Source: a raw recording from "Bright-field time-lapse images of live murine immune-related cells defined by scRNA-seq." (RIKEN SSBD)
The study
The depositors filmed single live mouse cells in bright field, then isolated each with an automated cell picker and profiled it by single-cell RNA sequencing, which gave its type. One set covers three cell lines (T cell, leukemia, hematopoietic progenitor); another covers primary blood CD4+ T, CD8+ T and B cells.

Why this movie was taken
It is one of many recordings in the three-line set, collected to pair a cell's appearance over time with its sequenced type; it was not chosen for any event. The lines were imaged as a mixture (inferred from the file name). This cell was typed as the hematopoietic progenitor line. Nikon Ti2-E inverted microscope, 20x objective, greyscale transmitted light, one focal plane, no label; brightness is optical contrast and depends on focus. 30 frames, 1 min apart, 0 to 29 min. The field is 32 x 32 µm, enlarged 4x to 0.08 µm per pixel, with fixed contrast and no averaging. The crop appears re-centred on the cell in each frame (inferred), so travel cannot be measured. No treatment is recorded; medium, temperature and substrate are unknown.

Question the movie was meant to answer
What do the shape, outline and internal texture of a cell of this line look like over 29 min, and do they change?

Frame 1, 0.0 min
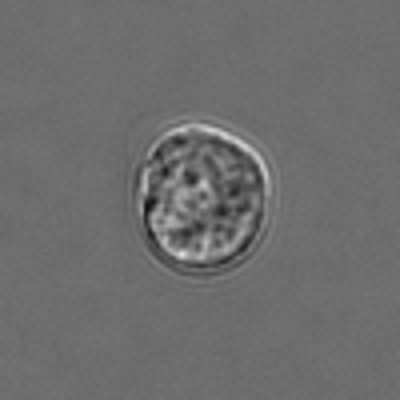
This is a single mouse hematopoietic progenitor-line cell, a proliferating blood precursor that, in most such lines, lives in suspension or only loosely attached. Cells of this kind carry a large nucleus in a thin shell of cytoplasm packed with mitochondria, vesicles and ribosomes. Beneath the membrane, an actomyosin cortex pulls inward against internal pressure and tends to round the cell. Where actin polymerises or the cortex loosens locally, the surface can bulge or ruffle. The recording asks how stable that outline and the internal texture are over half an hour in a cell whose identity was later read from its RNA.

At the start the cell is rounded and intact, about 10 by 11 µm, with no uropod, lamella or detached bleb, so cortical tension appears to dominate its shape. It is not a perfect sphere: one shoulder is flattened and there is a small notch in the opposite flank, probably slight local differences in cortical tension or a shallow surface fold. The interior is densely granular, consistent with organelle-rich cytoplasm above and around the nucleus, but without a label no granule can be named and no nuclear border is clear. I see no cleavage furrow or shrunken, fragmented body, so nothing here suggests cytokinesis or late apoptosis. One frame cannot show whether the cortex or organelles are moving.

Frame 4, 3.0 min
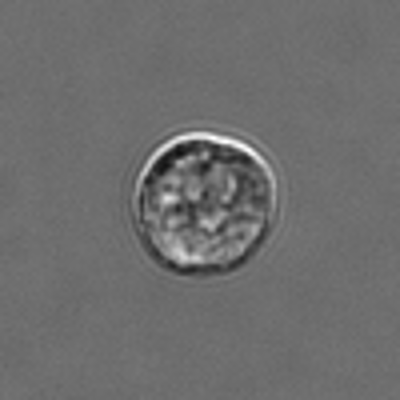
The cell keeps reshaping its surface from minute to minute while staying compact, so its cortex is probably being remodelled rather than holding a fixed rounded form. The flattened shoulder and flank notch give way to a cap with sloping shoulders at 1 min. By 2 min the opposite shoulder is flattened and a smooth, granule-poor margin swells along one flank. By 3 min that margin is gone and the cell is nearly circular, about 11 µm across, with only shallow dents left. The notch was therefore transient, not a stable fold.

A likely cause is local actomyosin contraction beside briefly weakened cortex, where pressure pushes out a shallow bleb-like bulge before new cortex pulls it back. A low actin ruffle would look similar. The granules also rearrange so much that none can be followed across a minute, which fits organelle movement, but rolling of a loosely attached cell or a focus shift could contribute to both changes.

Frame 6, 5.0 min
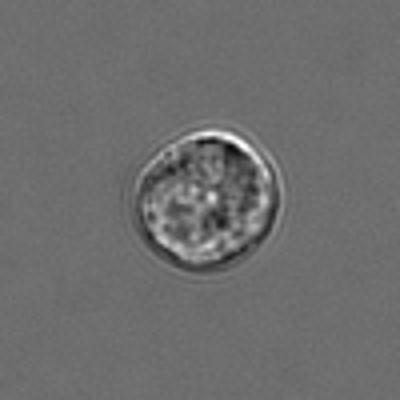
The cell keeps shifting shallow deformations around its surface without committing to a front or rear, which suggests a cortex under tension that varies locally and is quickly rebalanced. The slight dent beside the cap deepens into a shallow concavity by 4 min. By 5 min that shoulder is convex again, and the opposite shoulder has become a long, nearly straight slope. Overall width stays about 11 to 12 µm, so the cell appears to redistribute its contents rather than clearly swell or shrink. Myosin contraction and actin turnover could do this within a minute, although rolling could also bring a different profile into view.

The cytoplasm shows a smooth, granule-poor crescent along the margin away from the cap at 4 min; by 5 min that margin is granular again and the whole texture looks finer. Organelles may have flowed back into it, but a small focus change could also sharpen the texture. A bright central granule at 4 and 5 min might be the same body, though one-minute sampling cannot prove it.

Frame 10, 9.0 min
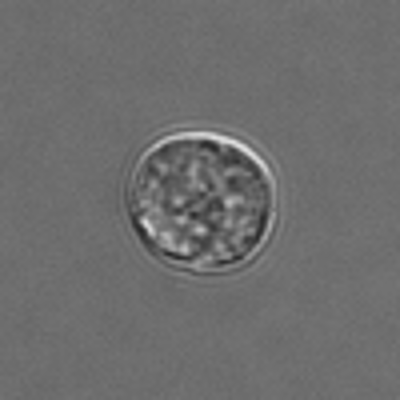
The cell loses its angular profile and settles into a smoother, rounded form, as expected if cortical tension evens out after each local deformation. The long straight shoulder of 5 min has filled out by 6 min, while the other shoulder flattens; the cell is nearly circular at 7 min and keeps a rounded outline with only a gentle slope at 8 and 9 min. Its width remains about 11 to 12 µm, and no lasting protrusion or front forms. A small step in the margin opposite the cap at 9 min may be a shallow fold or the edge of a low bulge.

At 7 min the cytoplasm shows a curved boundary separating a large rounded interior from a peripheral crescent holding a distinct granule. This could be the edge of the nucleus, briefly brought into focus, but it is gone by 8 min and so remains a guess. Most granules still rearrange too much to follow, but two perhaps can be: the bright granule near the centre keeps its 5 min place within about 0.2 µm at 6 and 7 min, and a dark granule beside it shifts by less than 1 µm a minute from 6 to 8 min. If each is one body, the cell turned little at first, though a bright centre could also come from the rounded cell focusing light.

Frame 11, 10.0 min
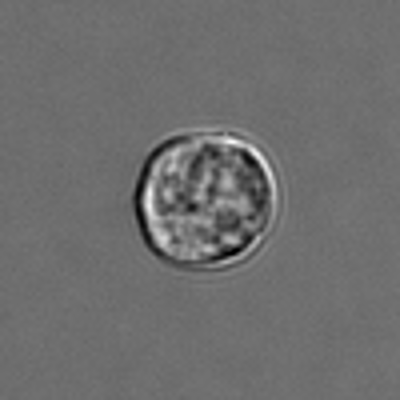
The cell stays rounded but again redistributes its small surface irregularities, so the smooth form of 8 to 9 min was a pause in cortical remodelling, not a settled state. The small step in the margin seen at 9 min is gone, which makes a transient fold or low bulge more likely than a lasting structure. One flank now comes to a blunt corner, and the margin diagonally below the opposite flank has flattened. Local actomyosin contraction could produce both within a minute, though rolling could also present a new profile. The cell measures about 11 µm, too close to earlier values to call shrinkage.

The interior looks coarser, with a rounded, darker body about 2 µm wide off-centre. It could be a vesicle or a nucleolus, but neither can be identified without a label. The flank with the blunt corner also gains a heavy dark edge, so a tilt or focus change probably contributes to the new texture.

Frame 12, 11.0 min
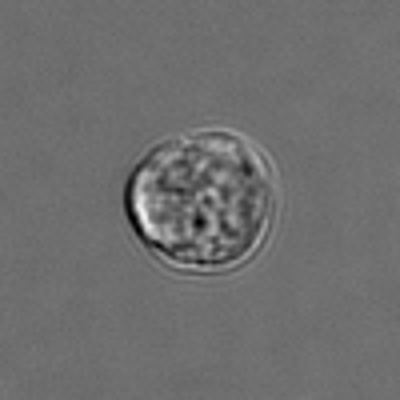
The cell pushes out a low, broad bulge at one shoulder while the rest of its surface stays taut, another local and shallow imbalance in the cortex. The bulge is set off from a newly sloping neighbouring shoulder by a small notch, and the material beneath it looks paler and less granular than the main body. This would fit cytoplasm pressed into a patch of weakened cortex, as in a shallow bleb, although an actin-driven ruffle or a fold brought into view by rolling could look the same.

The blunt corner of 10 min has rounded off and the flattened margin across from it is convex again, so both were short-lived. A small step now marks the lower end of the dark-edged flank. Width is about 12 µm, within the earlier range, so swelling is not shown.

The rounded dark body is no longer recognisable and a compact dark granule lies nearer the centre; nothing shows that they are the same structure.

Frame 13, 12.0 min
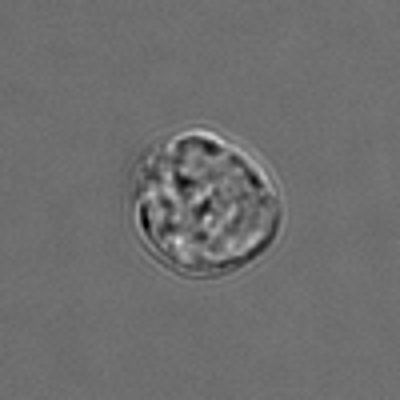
The cell draws in the broad bulge of 11 min and becomes angular again, so that bulge was short-lived, as expected if a weakened patch of cortex regains actomyosin tension. Its outer flank is now a long, nearly straight slope ending in a blunt corner, and a narrower rounded cap remains beside it, set off by a very shallow dip. The cap could be what is left of the bulge or a new bulge next to it; one-minute sampling cannot separate these. Width is still about 11.5 to 12 µm, so contents were probably redistributed without a clear volume change.

The flank beside the cap, opposite the slope, loses its crisp border and looks thin and granular, perhaps a low ruffle or a margin lying out of focus. The heavy dark edge has also largely left its former flank, and a dark rim now marks the lower margin. The upper rim stays bright as before, so this uneven edge shading may be optical and is no test of whether the cell rolled. The coarser granule pattern leaves organelle movement, rolling and focus unresolved.

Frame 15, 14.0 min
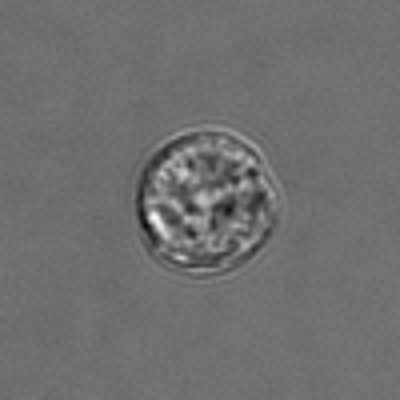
The cell takes back its angular shape and rounds up again, consistent with cortical tension evening out after a local disturbance. By 13 min the narrow cap has flattened, and a notch cuts into the shoulder that was a straight slope at 12 min, beside a thin, poorly granular strip of margin. This may be a low ruffle or shallow bleb meeting tauter cortex, or a membrane fold. By 14 min only a slight dent and a blunt corner remain there, so the notch was brief. Width stays about 11 to 12 µm, with no clear volume change.

The opposite flank, thin and blurred at 12 min, passes through a sloping profile at 13 min and is smoothly convex by 14 min. A ruffle may have been withdrawn, but a heavy dark edge now lines this flank, so tilt or focus may explain part of the change. A bright streak just inside its lower part lies almost where a bright band accompanied the dark edge at 10 and 11 min, so light refracted by the curved margin could explain it as well as a vesicle or fold.

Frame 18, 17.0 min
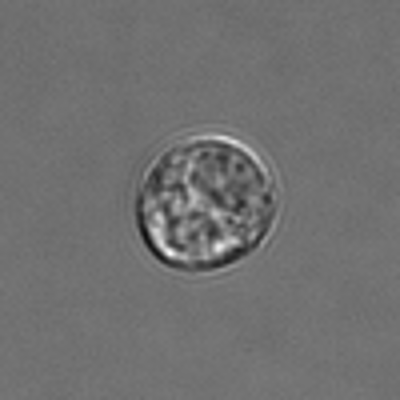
The cell keeps making shallow, short-lived deformations and then rounding up, as a tense cortex that repairs local imbalances would. The blunt corner is smoothly convex by 15 min, while the opposite shoulder becomes a slope ending in a small step and the lower margin flattens. By 16 min that slope has filled out, but the lower flank opposite it is flattened and creased, perhaps a membrane fold or low ruffle. By 17 min it is smooth again, and the cell is slightly oval and about 11 µm across.

Inside, a finer-textured, rounded region about 5 to 6 µm wide lies against one shoulder at 16 and 17 min, partly bounded by a bright curved line. Its persistence makes an off-centre nucleus beside coarser, organelle-rich cytoplasm plausible, though unproven without a label. The bright and dark sides of the cell's edge keep the same sense from 14 to 16 min, so the edge gives no sign that the cell rolled; rolling, focus or internal rearrangement could each have brought this region into view.

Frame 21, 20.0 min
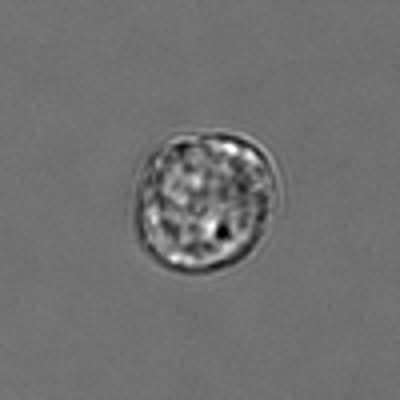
The cell keeps making shallow deformations and smoothing them out, consistent with a cortex that rebalances tension within a minute or so. At 18 min the lower flank flattens beside a small bulge. By 19 min a notch sits on the opposite lower flank, below a thin, granular margin that could be a low ruffle or bleb. By 20 min that notch is nearly smoothed out and only a small step marks the upper margin, but the cell has not rounded up: it is oval, about 12 by 10 µm.

A compact dark body about 1 µm across appears near the lower margin at 18 min. A similar body lies about 2 µm away at 19 min and shifts by less than 1 µm by 20 min, so it may be one structure, perhaps a vesicle, lipid droplet or dense granule. A bright granule near the centre moves only about 0.4 µm while the dark body makes its 2 µm step, and the interior texture stays more alike across that minute than at most other times, so turning of the whole cell explains the step poorly. Local transport fits better, although focus could have darkened a different granule. The finer-textured region loses its boundary by 18 min, leaving the nucleus reading without further support.

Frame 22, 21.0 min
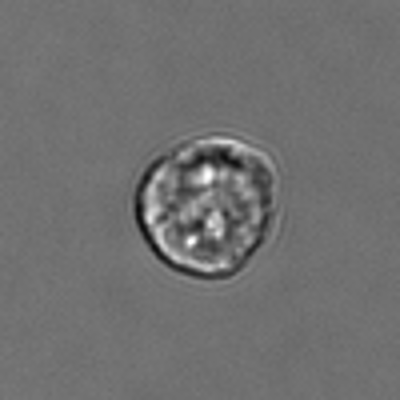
The cell raises a low, smooth cap about 6 to 7 µm broad along its upper margin, so the cortex is again locally out of balance after the smooth oval profile of 20 min. A notch separates the cap from the taut neighbouring flank, and a dark, uneven band runs about 1 µm beneath its rim. This fits a shallow bleb, with cytoplasm pushed past weakened cortex, although a thin ruffle or a fold turned into view could look the same. The band might be organelles at the bleb's base, but a similar band underlay the bright upper rim in the first minutes, when no such cap stood out, so it may only be light refracted at the edge. The lower flank diagonally opposite flattens into a straight slope ending in a blunt corner, while the cell stays about 11 to 11.5 µm across.

The compact dark body of 19 and 20 min is no longer visible. A bright body lies less than 1 µm from its place, but a bright granule already sat beside the dark one at 20 min and may simply have stayed. Whether the dark body left, or lost contrast with focus, is not shown. The dark edge deepens along the lower margin and the flank that already carried it, so focus probably changed too.

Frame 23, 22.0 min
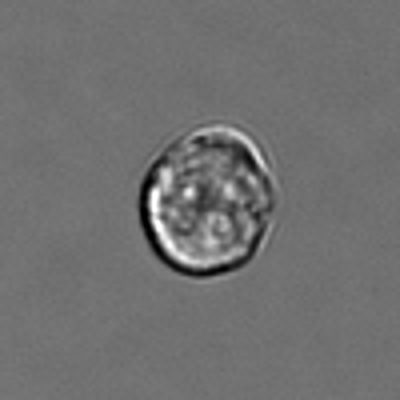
The cell lengthens toward its cap, so the bulge of 21 min is not withdrawn within a minute as most earlier ones were. It merges into a broad dome with sloping shoulders. The notch beside the cap opens into a nearly straight slope, and the cell becomes slightly egg-shaped, about 12 µm along the dome axis and just under 11 µm across. Growth on one axis with narrowing on the other fits cytoplasm pushed toward a yielding patch of cortex while the rest stays tense, without clear swelling. The dark band has thinned under the middle of the dome but stays heavy below one shoulder, always just inside a bright rim, so it cannot show whether organelles moved into the dome. Rolling that shows a longer profile could look the same.

The lower flank keeps its slope and blunt corner, and a small notch sits above it. A ring-like body about 1.5 µm wide lies where a bright body was at 21 min; a vesicle is possible, but the heavier dark edge on the opposite flank suggests that tilt or focus also changed.

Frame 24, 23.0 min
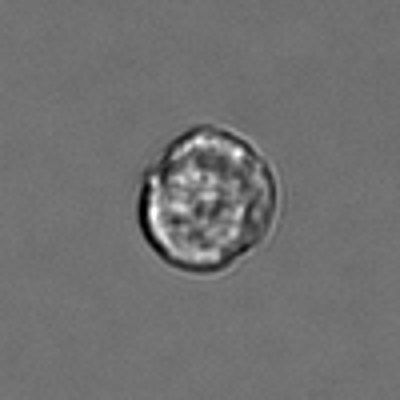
The cell stops extending its dome and bulges along one flank instead, so the yielding patch of cortex has probably shifted or a second one has opened. The long axis shortens slightly, to about 11.5 µm, while the width stays near 11 µm, and the flank that held a small notch at 22 min is now a smooth convex margin. Beneath it lies a smoother, granule-poor crescent about 2 µm wide and 6 to 7 µm long, slightly darker than the coarse granular body and partly set off from it by a dark line. This fits a broad, shallow bleb with few organelles in it, although a thin ruffle could look similar. A slight concavity marks its lower end, where the straight slope was.

On the opposite side, the dome again meets its neighbouring flank at a sharp step, perhaps a fold or a locally contracted cortex. The dome's rim has switched from bright to dark, so focus or tilt changed too, and the loss of the ring-like body does not show that a vesicle disappeared.

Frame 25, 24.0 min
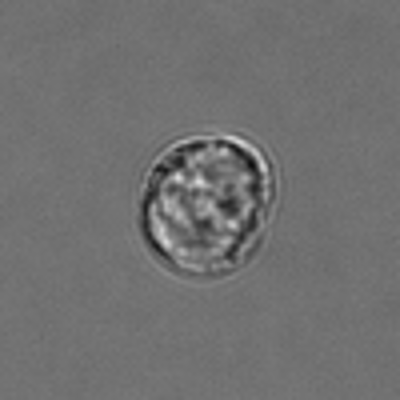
The cell evens out the sharp step beside its dome, and the dome merges into a smoothly curved upper margin, so its cortex has repaired that disturbance. The step was therefore brief, as expected of a transient fold or a local contraction that relaxed. The cell has not become round: it is a smooth oval, about 12 by 10 µm, with its long axis turned from the dome toward the neighbouring shoulder. Its projected area stays within the earlier range, so its contents were probably redistributed without clear shrinkage.

The granule-poor crescent on the flank narrows from about 2 µm to about 1 µm, and a dark, uneven line now separates it from the granular body. Its faint outer margin reaches further down and spans the former concavity. A bleb may be refilling with organelles as new cortex pulls it in while its base spreads sideways, though a thin ruffle wrapping that flank would look similar. The upper rim turns bright and the heavy dark edge opposite weakens, so focus or tilt also changed, and the dark patches under the former step and the dark body near the centre cannot be identified or traced to earlier granules.

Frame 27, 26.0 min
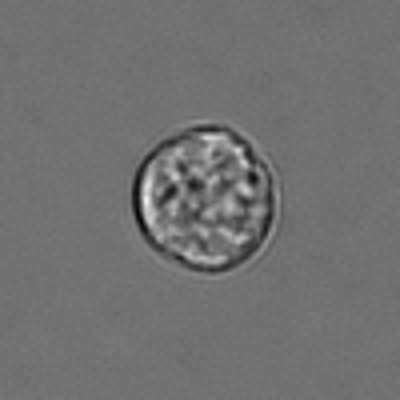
The cell loses its granule-poor crescent and becomes nearly circular, as expected if a shallow bleb was drawn back by new actomyosin cortex and organelles refilled the space. Retraction was not steady: at 25 min the crescent is still there along the lower flank, about 1.5 µm wide and with a smoother outer edge, although the dark line at its base has faded. By 26 min granular cytoplasm reaches almost to that margin. A withdrawn ruffle, or rolling that hid the crescent, could look the same.

The upper margin, thin and granular at 25 min, is taut by 26 min, but a small notch now cuts the shoulder above the former crescent, with a compact dark body about 1 µm across just inside it. The notch probably marks a new fold or local contraction. The cell measures about 11 by 11.5 µm, with no clear volume change. A dark edge now rings most of it, so focus also changed, and the dark bodies cannot be matched to earlier granules.

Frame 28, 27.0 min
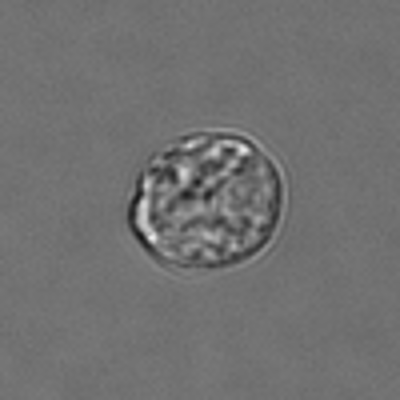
The cell leaves its near-circular profile and becomes slightly oval, about 12 by 11 µm, as one flank pushes out while the cortex smooths elsewhere. The shoulder notch of 26 min is now convex, so that fold or contraction lasted no more than about a minute. On the opposite flank, a small step marks the upper end of a low bulge about 4 µm long and just under 1 µm high. This fits a shallow bleb in briefly weakened cortex. A smooth bright strip lies beneath it, but the same flank showed one at 10, 11, 21 to 23 and 26 min without such a bulge, so the strip may be edge refraction and not granule-free cytoplasm. The margin above the bulge has flattened and lost its crisp border, perhaps a low ruffle or membrane out of focus. Lengthening on one axis with shortening on the other suggests redistributed contents, not swelling.

A finer-textured region about 5 µm across lies beneath the repaired shoulder, bordered by an oblique row of coarser granules. It resembles the possible nucleus of 16 to 17 min and modestly revives that reading. The dark edge has weakened around most of the cell, so rolling or focus may have exposed this region and hidden the dark body near the former notch.

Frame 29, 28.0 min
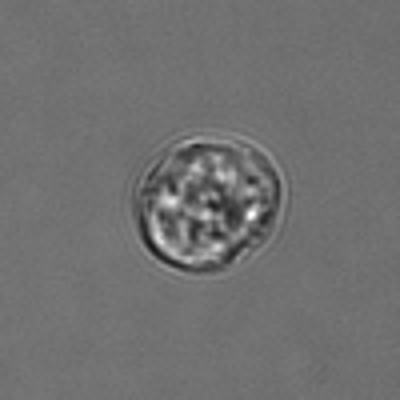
The cell draws in the low bulge of 27 min and rounds that flank. The step at the bulge's upper end is gone and the lower part of the flank is smoothly convex, as expected if new actomyosin cortex pulled a bleb in; blebs in other cells retract over about 1 to 2 min (PMC4632591). The disturbance reappears elsewhere: the lower flank diagonally opposite, smooth and convex before, is cut to a short straight slope, and a thin, granular strip of margin lies beside it. This could be a local contraction next to a low ruffle or shallow bleb, or a fold brought round by rolling. The flattening leaves the cell clearly oval, about 12 by 10 µm and among its most elongated outlines, yet with no lasting front and no clear volume change.

Coarse granules and a bright body about 1 µm across, perhaps a refractile vesicle or droplet, now occupy the side where the finer-textured region lay. The nucleus reading therefore gains no further support, although rolling or a focus change could have hidden that region within a minute.

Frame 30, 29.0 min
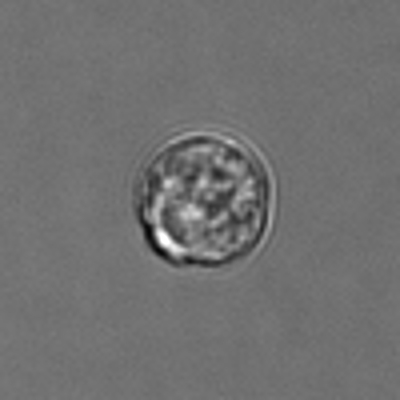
The cell repairs the flank that was cut to a slope at 28 min and pushes out a low bulge on the neighbouring lower flank, so it ends the recording still shifting local deformations around its cortex. The slope and its thin granular strip are now smoothly convex. The new bulge is about 4 to 5 µm long and well under 1 µm deep, with a small notch at each end. This fits a shallow bleb between tauter patches of cortex, though a ruffle or fold could look the same. A bright band lies beneath it, but this flank has carried such a band in several earlier frames without a bulge, so refraction at the edge is as likely as clear, organelle-free cytoplasm.

The rest of the outline is nearly circular, about 10.5 µm across. That is slightly smaller than recently but close to the starting size, so shrinkage is not shown. The bright body of 28 min is gone, which focus, rolling or transport could each explain.

Over 29 min the cell shows no lasting polarity, division or breakdown; its compact form persists while its surface details do not.

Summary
This hematopoietic progenitor-line cell stays compact while its surface is repeatedly disturbed and smoothed. Its cortex probably pulls inward through actomyosin tension; where it weakens, pressure can push out a shallow bleb, and new cortex can draw it back. In other cells blebs grow in 10 to 30 s and retract over 1 to 2 min (PMC4632591), which fits the pace seen here. Actin ruffles, folds or rolling could give similar profiles, and no label separates them.

Notches, slopes and low bulges come and go from the first minutes, usually within one or two, with rounder pauses at 7 to 9, 14, 17 and 26 min. A broad bulge at 11 min is largely gone by 12 min. The longest episode starts as a cap at 21 min, broadens into a dome at 22 min, and is followed at 23 min by a granule-poor crescent along one flank, which narrows at 24 min and is almost refilled by 26 min. Low bulges return at 27 and 29 min. The cell is most clearly oval, about 12 by 10 µm, at 20 and 28 min. Its projected area varies by only about 4% around the mean, without clear volume change, lasting polarity, division or breakdown.

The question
The movie answers the question partly. The cell has a rounded to slightly oval outline and a densely granular interior, and both general features last from 0 to 29 min. Its outline changes in detail: it has a flattened shoulder at 0 min, a blunt corner at 10 min, a smoother oval form at 20 min, a marginal crescent at 24 min and a notched bulge at 29 min. The outline changes are clear, but whether the surface deformed or the cell turned is not. Granule patterns one minute apart are on average barely more alike than patterns five or more minutes apart, whereas another cell of this line, filmed in the same way, keeps much of its texture from minute to minute. So the visible interior of this cell is replaced quickly, but one focal plane cannot divide that between organelle movement, rolling and focus. The uneven bright and dark edge does not settle it, because its bright side nearly always stays on the same side of the field.

One cell cannot define its line, and re-centring hides migration. Of three other recordings of this line, two show cells with lumpier or more angular outlines and one shows a cell with a knob-like tail throughout, so this cell's compact form is not shared by all of them.

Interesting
1. The 21 to 25 min disturbance may be a bulge that shifts around the cortex, as travelling blebs do in some other cells, or separate events. Confidence is low to moderate. Imaging membrane, F-actin and myosin every few seconds in 3D would distinguish these from rolling; myosin inhibition would test whether contractility is needed.

2. A finer-textured region about 5 to 6 µm wide at 16 to 17 min, with a similar one at 27 min, could be an off-centre nucleus that comes into view as the cell turns. Confidence is low, because it vanishes between sightings. A live DNA dye with focal stacks would test identity and rotation.

3. A compact dark body about 1 µm across, seen from 18 to 20 min, may move about 2 µm in one minute and then less than 1 µm. A bright granule near the centre hardly moves during the larger step, which favours local transport over turning of the whole cell. It could be a lipid droplet, vesicle or dense granule. Confidence that it is one structure is moderate; its identity is unknown. Lipid and lysosome dyes, with rapid 3D tracking relative to the nucleus, would test this.

